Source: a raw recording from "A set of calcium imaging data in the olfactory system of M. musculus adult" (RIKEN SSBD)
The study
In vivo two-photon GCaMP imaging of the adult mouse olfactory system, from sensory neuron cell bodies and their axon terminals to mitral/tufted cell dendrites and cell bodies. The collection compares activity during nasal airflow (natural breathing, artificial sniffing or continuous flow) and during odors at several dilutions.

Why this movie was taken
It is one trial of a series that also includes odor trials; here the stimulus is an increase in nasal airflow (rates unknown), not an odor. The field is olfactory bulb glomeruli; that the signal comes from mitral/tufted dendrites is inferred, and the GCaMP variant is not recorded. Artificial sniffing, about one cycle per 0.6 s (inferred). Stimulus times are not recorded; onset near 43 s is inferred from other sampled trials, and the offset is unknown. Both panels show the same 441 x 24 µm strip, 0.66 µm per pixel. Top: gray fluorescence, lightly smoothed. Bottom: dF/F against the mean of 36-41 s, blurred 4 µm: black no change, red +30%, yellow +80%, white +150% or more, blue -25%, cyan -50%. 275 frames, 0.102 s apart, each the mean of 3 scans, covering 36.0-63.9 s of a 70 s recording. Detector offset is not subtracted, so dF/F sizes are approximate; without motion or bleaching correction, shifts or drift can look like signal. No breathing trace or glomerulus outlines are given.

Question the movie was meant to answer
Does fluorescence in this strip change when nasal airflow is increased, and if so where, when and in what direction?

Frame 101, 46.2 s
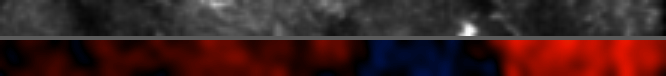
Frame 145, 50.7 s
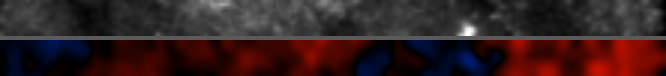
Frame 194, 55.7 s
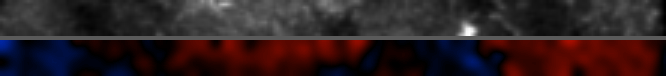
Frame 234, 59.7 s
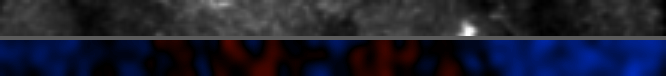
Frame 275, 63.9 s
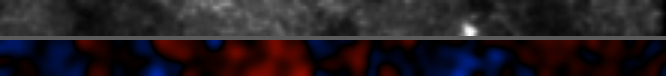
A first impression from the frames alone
Flow excites the same tufts that an odor suppresses. In this movie the far end rises strongly and its sniff swing nearly doubles. The earlier notes on a benzaldehyde trial of the same strip report a fall of about 20% and near loss of the rhythm there while neighbours keep pulsing. The opposite signs suggest (inference) that odor-recruited inhibition, or odor antagonism at the receptor, can override mechanical or airflow drive to one glomerulus. The odor trial is not shown in these sheets.

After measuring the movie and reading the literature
Airflow excites tufts that benzaldehyde silences
In one trial each, the same patch of mouse olfactory bulb brightened and pulsed more strongly when nasal airflow rose, but dimmed and almost stopped pulsing with each sniff when benzaldehyde was given, and each change was followed by its opposite afterwards.

Whether odor overrides raised airflow was not tested: the two were never combined, and there is one trial of each. What follows is two trials at one patch of one strip.

With each sniff, the tufts at the right end light up more strongly than the rest of the field. When airflow rises they brighten by about 29% within a sniff and stay raised, slowly declining, for about 12 s. The sniff amplitude grows 1.7-fold. They then fall about 12% below the start with weaker pulses, so the first reader's frames 80-275 hold an excitation and then an undershoot.

Under benzaldehyde the same tufts do the reverse. The pulse due near 43.7 s is missing, the mean settles at -21%, and 9 of 9 following sniffs swing by 0.030 or less, against 0.139 on average before. Pulsing partly returns from 53 s and fully at 55.6 s, settling about 20% above the old baseline. Neighbours brighten and pulse more strongly meanwhile, so breathing had not failed.

The place is the same: 7 of 7 columns across the far end show both signs, none of the 7 does in a null window, and 3 of 28 do elsewhere, two of those at its border. Seven columns are probably one or two glomeruli, not seven samples. Alignment is 0.97-0.98, motion could add about 6%, and averaging three scans cannot flatten a 0.6 s rhythm only in one patch and only during odor. Clipped black pixels affect the gray panel slightly, not the dF/F panel.

The cause is open. A missing first pulse and near-total silence suit lost input from the nose, as PMC8059884 finds for most suppressed tufts. But the excited neighbour leads by 0.1-0.2 s, the rhythm escapes early, and a small wedge is first excited and then silenced, which suit inhibition recruited in the bulb. PMC8059884 also found suppression commoner in calcium than in glutamate under anesthesia. I hold the two about equal, 45% each. That the rhythm is mechanical rather than driven by trace odor is likewise inferred.

Odor suppression of tufts and airflow sensitivity of the bulb are known. I found no paper showing both signs in one patch with opposite aftereffects, but the probable source, Iwata et al. 2017, could not be read, and the file label places these trials in its Figure 4. Imaging sensory terminals here, with odor during raised airflow and repeats, would decide.

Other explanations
1. Different planes in the two trials: about 3%. For: a 2.6 um lateral offset; far-end baseline is about 20% brighter in the odor trial after alignment (0.103 against 0.085). Against: NCC 0.97-0.98, similar baseline rhythm in both (0.061, 0.068).

2. Motion, focus change or bleaching: <3%. Against: motion <=1 px, static-shift effect <=6%, bright body stable, both signals reverse. For: a weak correlation of far-end F with sideways shift in the odor trial (r = 0.33).

3. Airflow fell during the odor trial: about 3%. Against: L2, L3 and Mid rhythms grew.

4. Bulbar lateral or feed-forward inhibition: about 45%. For: L3 excitation leads by 0.1-0.2 s; the wedge first rises to +0.30 at 43.6 s, then falls to about -0.14 with amplitude 0.044 -> 0.010; partial escape while the far end is still suppressed. Against: no initial rise in the far end, whose first pulse is already missing; PMC8059884 saw no widespread surround inhibition.

5. Lost sensory input: about 45%. For: near-total silence from the first affected pulse; rebound after odor fits relief from adaptation. Against: the lag and the escape above.

6. The airflow response is trace odor or greater odor access, not mechanosensation: about 25%, a separate question from 4 and 5, undecided here.

7. Post-odor overshoot as relief from adaptation or as rebound excitation: undecided.

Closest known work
Nearest opened: PMC8059884 (passages read), glutamate and calcium imaging of mouse mitral/tufted tufts. Same: odorants suppress tuft signals in some glomeruli (pure glutamate suppression in 54 of 748 glomerulus-odor pairs, biphasic in 26 of 748), attributed mainly to reduced excitatory drive; inhaled clean air can itself lower ongoing release. Different: no contrast with an airflow increase in the passages read. Left as possibly new: both signs in one patch, airflow up and odor down, with opposite aftereffects.

PMC7335155 (passages read): mixture antagonism and some inhibitory responses in sensory neurons. Same: receptor-level suppression. Different: odor against odor. It cites Inagaki et al. 2020 (not read), the nearest lead for odor inhibition of sensory neurons in vivo.

PMC7378796 (passages read): sniff-locking in sensory and bulb neurons without odor, at least partly mechanosensory. Different: no odor silencing of airflow drive in the passages read.

PMC3027679 (passages read): nasal flow rate changes rat mitral/tufted patterns with deodorized air and with odor. Different: electrophysiology, no identified glomerulus with opposite signs.

PMC3610170 (passages read): sniff-locked tuft calcium in mice. Different: no opposite signs for airflow and odor in the passages read.

PMC6367436 (abstract only): lateral inhibition from a few surrounding glomeruli.

PMC8691435 (abstract only): honey bee antennal lobe superposes air and odor codes.

PMC4299258 and PMC7443284: tried, not in the open collection.

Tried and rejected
Measurements against my reading:
- Neighbour excitation (L3) leads far-end suppression by 0.1-0.2 s, against a purely receptor-level account, though confounded by when the pulse is due.
- The rhythm partly escapes from 53.3 s while the far end is still suppressed.
- The inverse relation is not general: left of x=500 the flow and odor maps are uncorrelated (r = 0.00); outside the far end only 3 of 28 columns share it.
- The far-end baseline is about 20% brighter in the odor trial.
- Far-end F weakly follows motion in the odor trial (r = -0.16 and 0.33; airflow trial -0.02 and 0.09).
- 2.3% of far-end gray pixels are near black during odor.

Dropped: a phase-shift claim (raw phases at 1.66 Hz drift because the best fit is 1.668 Hz). The earlier statement that no lag could be resolved is replaced by a check. One script failed on a key error and was rerun.

